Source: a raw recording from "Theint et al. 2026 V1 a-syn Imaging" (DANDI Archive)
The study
Thy1-jRGECO1a mice received alpha-synuclein pre-formed fibrils, which seed aggregates, or a control solution in primary visual cortex (V1), and were imaged awake through a cranial window over the following months. The study asks how cortical alpha-synuclein pathology relates to spontaneous and visually evoked activity.

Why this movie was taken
It is one of many sessions across mice, months and visual conditions; nobody chose it for what it shows. Mouse 342, awake and head-fixed, 3 months after injection; fibrils or control is not stated. Two-photon imaging, upper layers of V1. Left: jRGECO1a fluorescence, brighter when neurons and their processes fire; it does not report aggregates. Right: same field, dF/F against each pixel's 30th percentile, black 0% to white +85%; faint flickering grain is photon noise. By protocol, gratings in one of 8 directions for 1 s, then 3 s gray; onsets and directions are not in the file. Excerpt 0 to 59.6 s, 150 frames, each averaging four raw frames taken at 10 Hz (0.4 s per frame). Stated pixel size 1.1 µm. Frames rigidly aligned; motion in depth remains. Bleaching not corrected; fixed contrast, smoothed; orientation may be rotated or mirrored.

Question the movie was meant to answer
Which neurons change their fluorescence during grating viewing, when, and how strongly?

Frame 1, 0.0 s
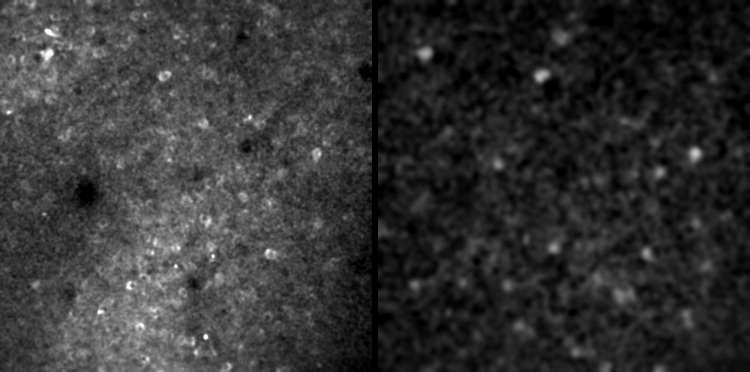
The upper layers of visual cortex are caught with a dozen or more neurons active and their neuropil modestly raised. Compact, soma-sized spots stand above their own baseline in dF/F, the strongest scattered through the upper half and flank of the field, while the tissue between them sits about 10% above baseline. Thy1 drives jRGECO1a mainly in excitatory pyramidal neurons. When such a cell spikes, voltage-gated channels admit calcium, the indicator binds it and brightens, then fades within a few tenths of a second once firing stops (half-decay 110 to 180 ms in Thy1-jRGECO1a lines, in anaesthetised V1 [PMC6181368]), so each spot probably reports spikes fired during this frame.

In the raw image several somata appear as rings, because the indicator fills the cytoplasm and is largely kept out of the nucleus. The haze between them is neuropil, the mesh of dendrites and axons, and the dark round gaps are probably blood vessels. A few small, very bright spots have little dF/F, so their brightness need not mean firing; they could be calcium-loaded cells or fluorescent deposits.

V1 neurons normally prefer particular orientations or directions, so successive gratings should recruit different subsets. The experiment asks whether synuclein pathology alters that recruitment. One frame cannot separate visual responses from spontaneous or arousal-linked firing, and neither stimulus timing nor treatment is known here.

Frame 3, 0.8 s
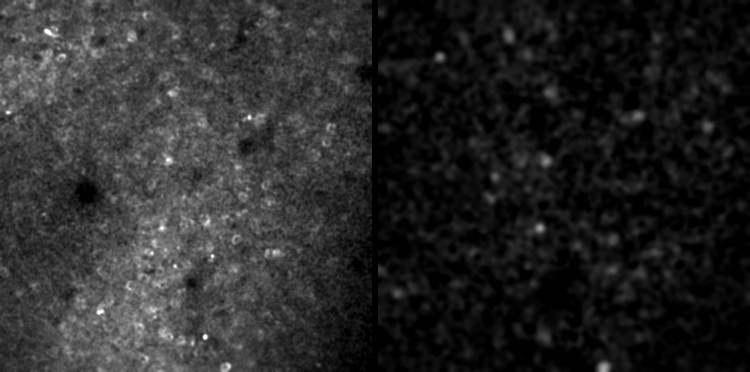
The active set turns over almost completely within 0.8 s, as expected when small groups of neurons fire brief bursts in turn. The strongest somata at the start lose nearly all their dF/F by 0.4 s. At that point a cell near the centre stands out briefly, while one neuron on its flank stays bright before fading by 0.8 s. Only scattered, mostly weaker somata then remain, apart from one at the lower edge that has just lit.

Calcium clearance is fast enough for these losses. In Thy1-jRGECO1a lines the signal halves in 110 to 180 ms [PMC6181368], so a neuron that stops firing can lose most of its brightness between two 0.4 s frames. A ring that fades from the raw image may therefore be a cell falling silent. The large vessel-like gap keeps its width, giving no sign of a large change of focal plane, though a small one cannot be excluded.

Neuropil dF/F also falls across the field, from about 10% to 4%, which could mean that shared input or arousal is subsiding. No coordinated recruitment suggests a grating response here.

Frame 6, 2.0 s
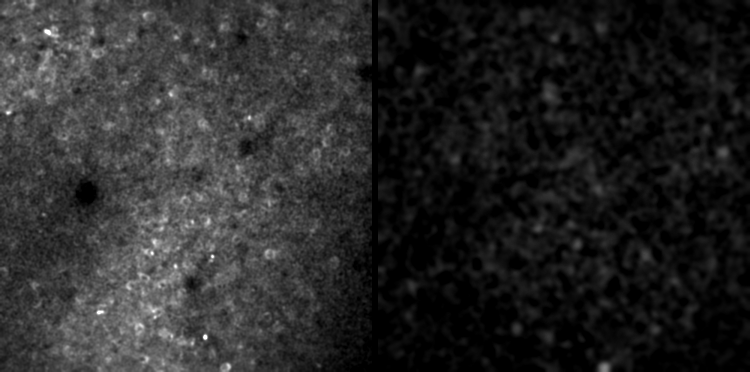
The local network falls nearly silent by 2.0 s, as the last few neurons taper off their firing. One neuron just below the centre climbs to 1.2 s, dims at 1.6 s and is almost at baseline by 2.0 s. A neighbour that brightens at 1.2 s fades similarly. With a half-decay of 110 to 180 ms, jRGECO1a would empty faster than this after a single burst, so these cells probably kept firing at a falling rate while pumps and exchangers removed the calcium. Several somata stand out only at 1.6 s, which is compatible with one short burst each, although single-frame events are the hardest to verify.

Neuropil dF/F rises slightly at 1.2 s, to about 7%, then falls, perhaps a brief, weak wave of shared input.

The neuron at the lower edge alone keeps a clear signal from 0.8 s onward. It dips at 1.6 s and partly recovers at 2.0 s, so repeated firing explains it better than slow calcium clearance. Without stimulus times, the quiet at 2.0 s cannot be assigned to gray screen or to a grating that failed to drive these cells.

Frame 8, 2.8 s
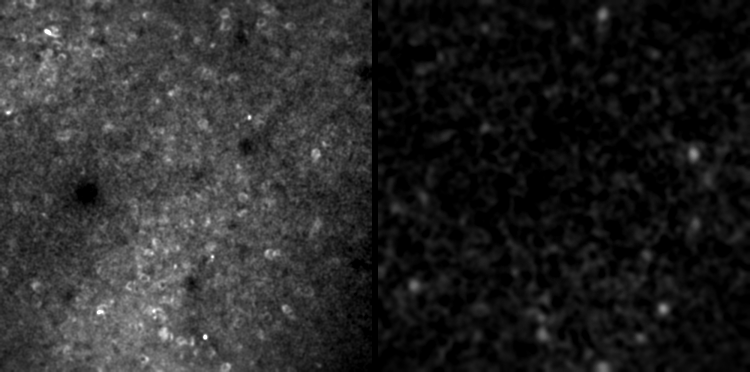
The network leaves its quiet spell as a handful of scattered neurons brighten together by 2.8 s: one near the upper edge, one on the right flank, and several in the lower field. Nearly all were close to baseline at 2.4 s. Calcium entry during a spike burst can raise jRGECO1a that quickly, so these cells probably began to fire within the last frame. Neuropil dF/F is at its lowest at 2.4 s and only edges up in the lower field, from about 2 to 5%, so a broad wave of shared input has not yet arrived, though one could be starting.

A soma on the flank beyond the large vessel-like gap brightens only at 2.4 s and has mostly faded by 2.8 s, which fits one short burst given this indicator's fast decay. The gap itself keeps its width, so nothing here points to refocusing.

The lower-edge neuron dims at 2.4 s and partly recovers, which again favours repeated firing over slow clearance. Whether the newly bright cells hold their signal, and whether neuropil joins them, will show if this is shared recruitment.

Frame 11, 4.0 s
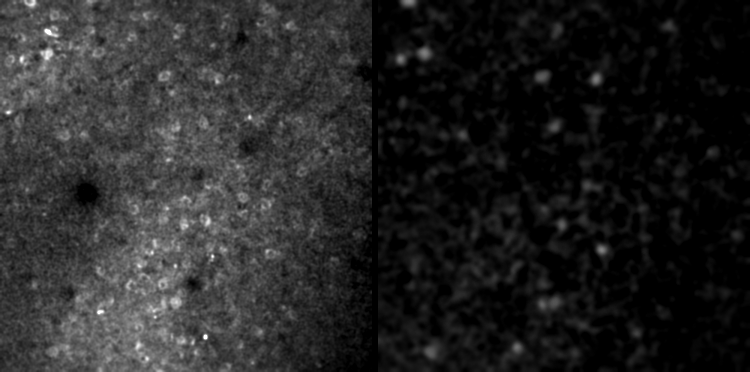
The upper-layer network now shows its first broad rise with many neurons recruited: neuropil dF/F climbs across most of the field at 3.2 s, to about 16% in the lower field and 11% in the upper, stays up at 3.6 s and falls nearly to baseline by 4.0 s. Some thirty soma-sized spots exceed 30% dF/F at 3.2 and 3.6 s, against half a dozen just before. Calcium in many axons, dendrites and somata at once points to a wave of shared input. Its duration of about 0.8 s would suit a 1 s grating, but arousal or spontaneous activity could also drive it.

Two touching neurons in the lower centre brighten with the neuropil, hold through 3.6 s, then dim together. A neuron in the upper field follows a similar course, and one at the top edge fades more gradually through 4.0 s. The neuron beside the large vessel-like gap joins at 3.2 s only.

The cells that emerged at 2.8 s do not share one course. One in the lower flank strengthens at 3.2 s and is mostly gone by 3.6 s, and the lower-edge neuron weakens to little above the raised neuropil. Brief bursts followed by fast calcium clearance explain such losses.

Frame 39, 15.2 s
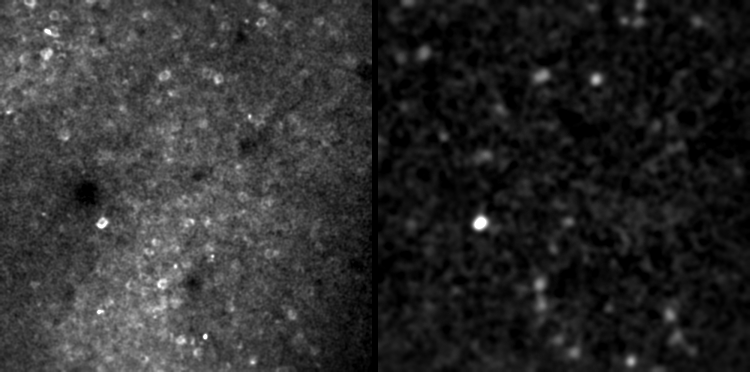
The network settles into a rhythm of shared rises about 4 s apart, and each rise recruits its own subset of neurons. After 3.2 s, neuropil lifts at 7.2 to 7.6 s (up to about 15% in the lower field), at 11.2 to 11.6 s (about 10%) and more weakly at 15.2 s (about 7%). That spacing equals the 1 s grating plus 3 s gray, so these are probably visual responses.

At 15.2 s the neuron beside the large vessel-like gap fires a strong burst: its cytoplasmic ring shines out and its dF/F reaches the top of the scale from a faint signal at 14.8 s. Two upper-field somata brighten with it. All three also lit at 3.2 to 3.6 s, three cycles earlier, whereas 7.2 s favoured a neuron above the gap, one on the upper flank and several in the lower field. Such selective recruitment is what orientation or direction preference predicts.

Firing also occurs between rises. One of the touching lower-centre neurons climbs from 4.4 s, stays near the top of the scale through 5.6 s and declines to 6.8 s, far longer than jRGECO1a takes to decay, so it probably fired continuously. A right-flank neuron is moderately bright from 13.6 to 14.4 s.

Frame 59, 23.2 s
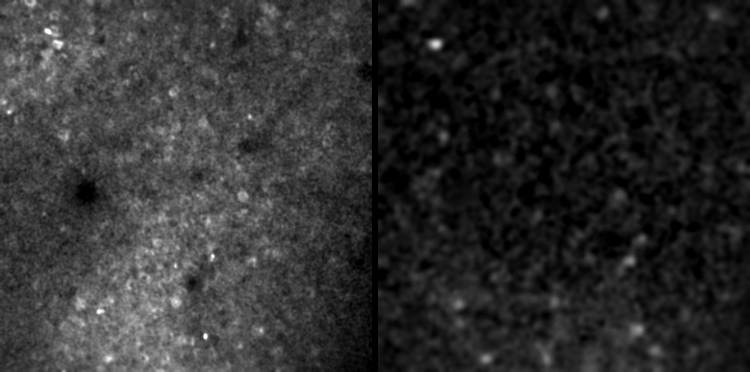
Single neurons fire strong bursts between shared rises, and the 4 s rhythm continues. The neuron beside the large vessel-like gap stays at the top of the scale through 15.6 s, falls to about 54% at 16.0 s and is gone by 16.4 s, a decay that supports spiking. The whole field is then near baseline until 17.2 s.

At 18.4 s neuropil rises about 10% ahead of the beat, with an upper-flank neuron saturating and one on the right lower flank close behind. Spontaneous or arousal-linked input is a plausible cause. The expected rise follows at 19.2 s, with the neuron above the gap at about 80%, dimming stepwise through 20.0 s. That neuron also lit at 7.2 s, three cycles earlier, so it may prefer a feature the two gratings share. Another, right of centre, climbs to its peak at 20.0 s after neuropil has fallen, so it must have been driven separately.

A lower-centre neuron peaks at 19.6, 22.0 and 22.8 s, probably in repeated bursts. At 23.2 s lower-field neuropil lifts again to about 9%, on the beat, with few strong somata. An upper-flank spot lights for that frame only, as it did at 20.4 s; brief firing or a small movement could explain it.

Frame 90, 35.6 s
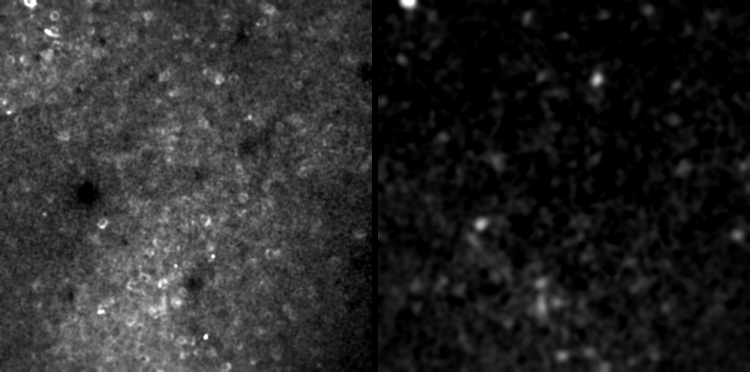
The network goes through its widest activation so far at 25.2 s, then returns to the 4 s rhythm and repeats an earlier pattern at 35.2 s. At 25.2 s neuropil reaches about 18% in the lower field and 14% in the upper, nearly fifty soma-sized spots exceed 30% dF/F, and one lower-field neuron stays saturated to 26.0 s and is still bright at 26.4 s. This falls between beats, so arousal or spontaneous input is more likely than a grating. The tissue pattern also matches its usual appearance least well here, so movement may add to it.

On-beat rises follow at 27.2 to 27.6 s (about 10% in the lower field), 31.2 s (weak) and 35.2 s. Between beats, a right-flank neuron is moderately bright by 32.0 s, peaks at 33.6 s, holds above 50% to 34.8 s and is near baseline by 35.2 s, so it probably fires repeatedly while neuropil stays low.

At 35.2 to 35.6 s the top-edge neuron saturates with the upper-field neuron, the neuron beside the large vessel-like gap and the lower-centre pair, the same cells as at 3.2 to 3.6 s. The 32 s between equals eight gratings, so the eight directions may recur in fixed order, each calling up its preferred neurons.

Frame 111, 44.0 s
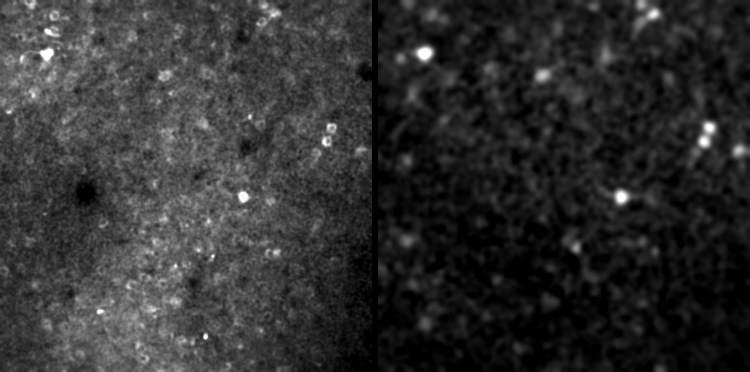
The network answers two more beats, and both resemble the beats eight gratings earlier. At 39.2 s neuropil rises about 10 to 11%, with a lower-field neuron, the neuron above the large vessel-like gap and an upper-flank neuron active, as at 7.2 s. One lower-centre neuron joins at 39.6 s, and almost nothing exceeds baseline at 40.0 to 40.4 s. Off the beat, a lower-flank neuron is bright at 42.0 s, dimmer at 42.4 s and nearly gone by 43.2 s, as expected of a brief burst followed by calcium clearance.

Lower-field neuropil rises at 43.2 s as a central neuron saturates. That neuron dims at 43.6 s and is gone by 44.0 s; it also lit at 11.6 s. The lower-centre neuron follows at 43.6 s.

By 44.0 s activity shifts: the lower field quietens, upper neuropil rises to about 11%, and neurons on the upper flank, right of centre and in a right-flank pair light strongly, one of the pair holding through 44.4 s. The first two were also active at 12.0 s, though less strongly, so part of this may be a delayed or offset response to the same grating. The pair and the upper neuropil did not rise then, so spontaneous or arousal-linked input probably adds to it.

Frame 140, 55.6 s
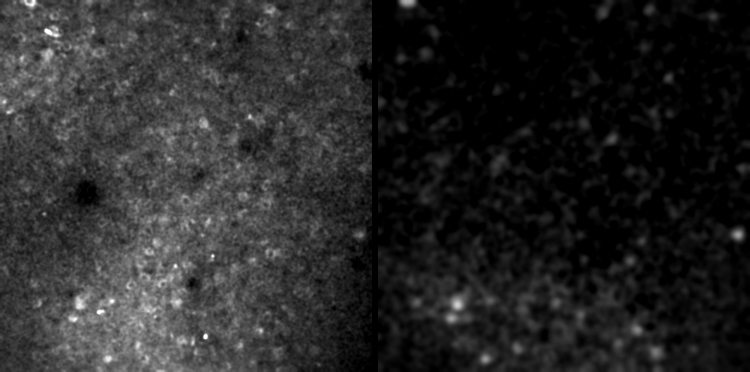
The network replays three earlier patterns on successive beats, each 32 s after its first appearance. At 47.2 to 47.6 s the neuron beside the large vessel-like gap saturates with the upper-flank and upper-field neurons and one in the lower centre, the set that lit at 15.2 to 15.6 s, although neuropil rises only about 5%. At 51.2 s neuropil rises about 11% across the field and the neuron above the gap lights strongly, as at 19.2 s. At 55.2 s lower-field neuropil rises about 11% as a lower-flank neuron saturates, then dims by 55.6 s; it was also bright at 23.6 s. Matches at eight gratings are strong evidence for selective visual responses.

The lower-centre neuron of the touching pair is driven partly off this rhythm. It is near the top of the scale at 51.2 to 51.6 s, falls by 52.4 s, saturates again at 53.2 s, then steps down through 53.6 and 54.0 s to near baseline, as expected of two bursts followed by calcium clearance. A streak joining the soma at 52.8 s may be its dendrite. A neighbour bright mainly at 53.6 s probably fires one short burst.

Lower-field neuropil lifts only slightly, to about 5%, at 53.2 s, so this off-beat episode is mostly local.

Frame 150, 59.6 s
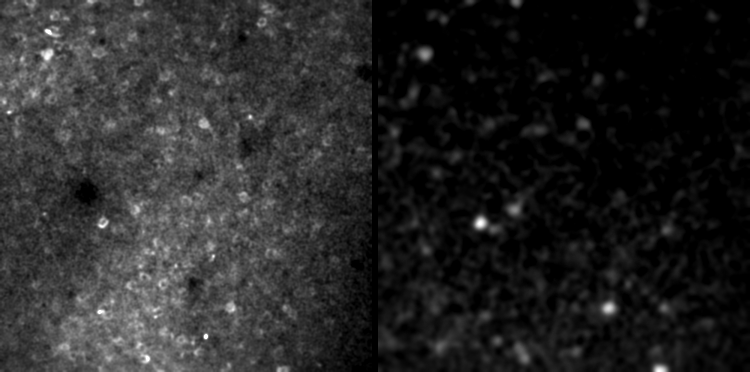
The network passes from one beat to the next over these 4 s, with separate bursts in between. The lower-field rise at 55.6 s is gone by 56.0 s, and neuropil lifts briefly in the upper field at 56.4 s, off the beat. A right-flank pair then fires: one neuron is near baseline at 56.8 s, bright at 57.2 to 57.6 s, dimmer by 58.0 s and near baseline by 58.8 s, while its partner follows more weakly. An upper-field neuron peaks slightly later, at 58.0 s. Neuropil stays low in the lower field, so these bursts are probably spontaneous or locally driven.

At 59.2 s, 4 s after the previous beat, neuropil rises across the field, to about 13% in the lower half and 8% in the upper, and some sixteen soma-sized spots exceed 30% dF/F. The neuron beside the large vessel-like gap brightens strongly and is brighter still at 59.6 s. A neighbour peaks at 59.2 s and halves by 59.6 s, and a lower-flank neuron stays bright through both frames. The timing fits a grating onset, as in earlier beats. The match with the pattern 32 s before, at 27.2 s, is only partial, so changing arousal or added spontaneous firing may have altered which cells answered.

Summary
Excitatory V1 neurons admit calcium when they spike. jRGECO1a binds it, brightens, and fades within a few tenths of a second as calcium is cleared (half-decay 110 to 180 ms in Thy1 lines [PMC6181368]); neuropil reports pooled signals in axons and dendrites.

The network rises every 4.0 s, at 3.2, 7.2, 11.2 s and so on to 59.2 s, as the grating cycle predicts. The rises are weakest near 15.2, 31.2 and 47.2 s. Half of all single-neuron peaks fall in the two frames (0.8 s) of this window, which occupy a fifth of the time. Each rise recruits its own subset of cells, and the pattern returns after 32 s, or eight gratings (mean correlation between such pairs 0.70, against about 0.2 at most other spacings). The gratings therefore probably ran in a fixed order of eight directions, driving selective neurons. In the same mouse, a grating session two months earlier shows both rhythms, and a black-screen session two months later shows neither.

Spontaneous or arousal-linked firing is added to this, most widely at 25.2 s, when movement may contribute, and in single cells such as the lower-centre neuron at 4.4 to 6.8 s. Abrupt single-cell losses fit fast indicator decay and need no refocusing. Small bright deposits show no shared loss of sharpness, though small depth shifts cannot be excluded.

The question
The movie answers much of it. Neuropil changes most consistently, for about 0.8 s from each presumed onset, by roughly 5 to 16% in the lower field. About a third of the 116 active spots repeat their responses 32 s later (correlation above 0.75, against about five by chance). The neuron beside the large vessel-like gap, an upper-field neuron and one at the top edge respond at 3.2, 15.2, 35.2 and 47.2 s; the neuron above the gap at 7.2, 19.2, 39.2 and 51.2 s; a central neuron at 11.6 and 43.2 s; a lower-flank neuron at 23.6 and 55.2 s. The strongest reach the +85% scale limit, so their true peaks are unknown. The lower-centre neuron joins some rises but also fires strongly between them.

Onset times are inferred from periodicity. Which direction each cell prefers, latency below 0.4 s, and any effect of synuclein cannot be judged.

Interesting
1. The same cells often answer two gratings three or five positions apart, as at 3.2 and 15.2 s or 7.2 and 19.2 s. These may be opposite directions of one orientation. Confidence is high for selective, stimulus-linked firing and low for this interpretation. Logged directions over many repeats would test it.

2. Upper-flank and right-of-centre neurons light about 0.8 s after the beat, at 12.0 and 44.0 s. This could be a delayed or offset response. At 44.0 s upper neuropil and a right-flank pair join, but they did not at 12.0 s, so arousal may have added to it. A general delay of upper behind lower neuropil is not supported: both peak in the same frame in nine of fifteen cycles. Confidence is low. Longer gratings, running and pupil records would separate these.

3. Several small bright spots persist with little dF/F. They could be indicator accumulated in lysosomes, as reported for jRGECO1a elsewhere [PMC4846379], lipofuscin, or calcium-loaded cells. They are not evidence of synuclein aggregates. Confidence is low. Spectral imaging, then matched histology for LAMP1 and phospho-synuclein, would identify them.

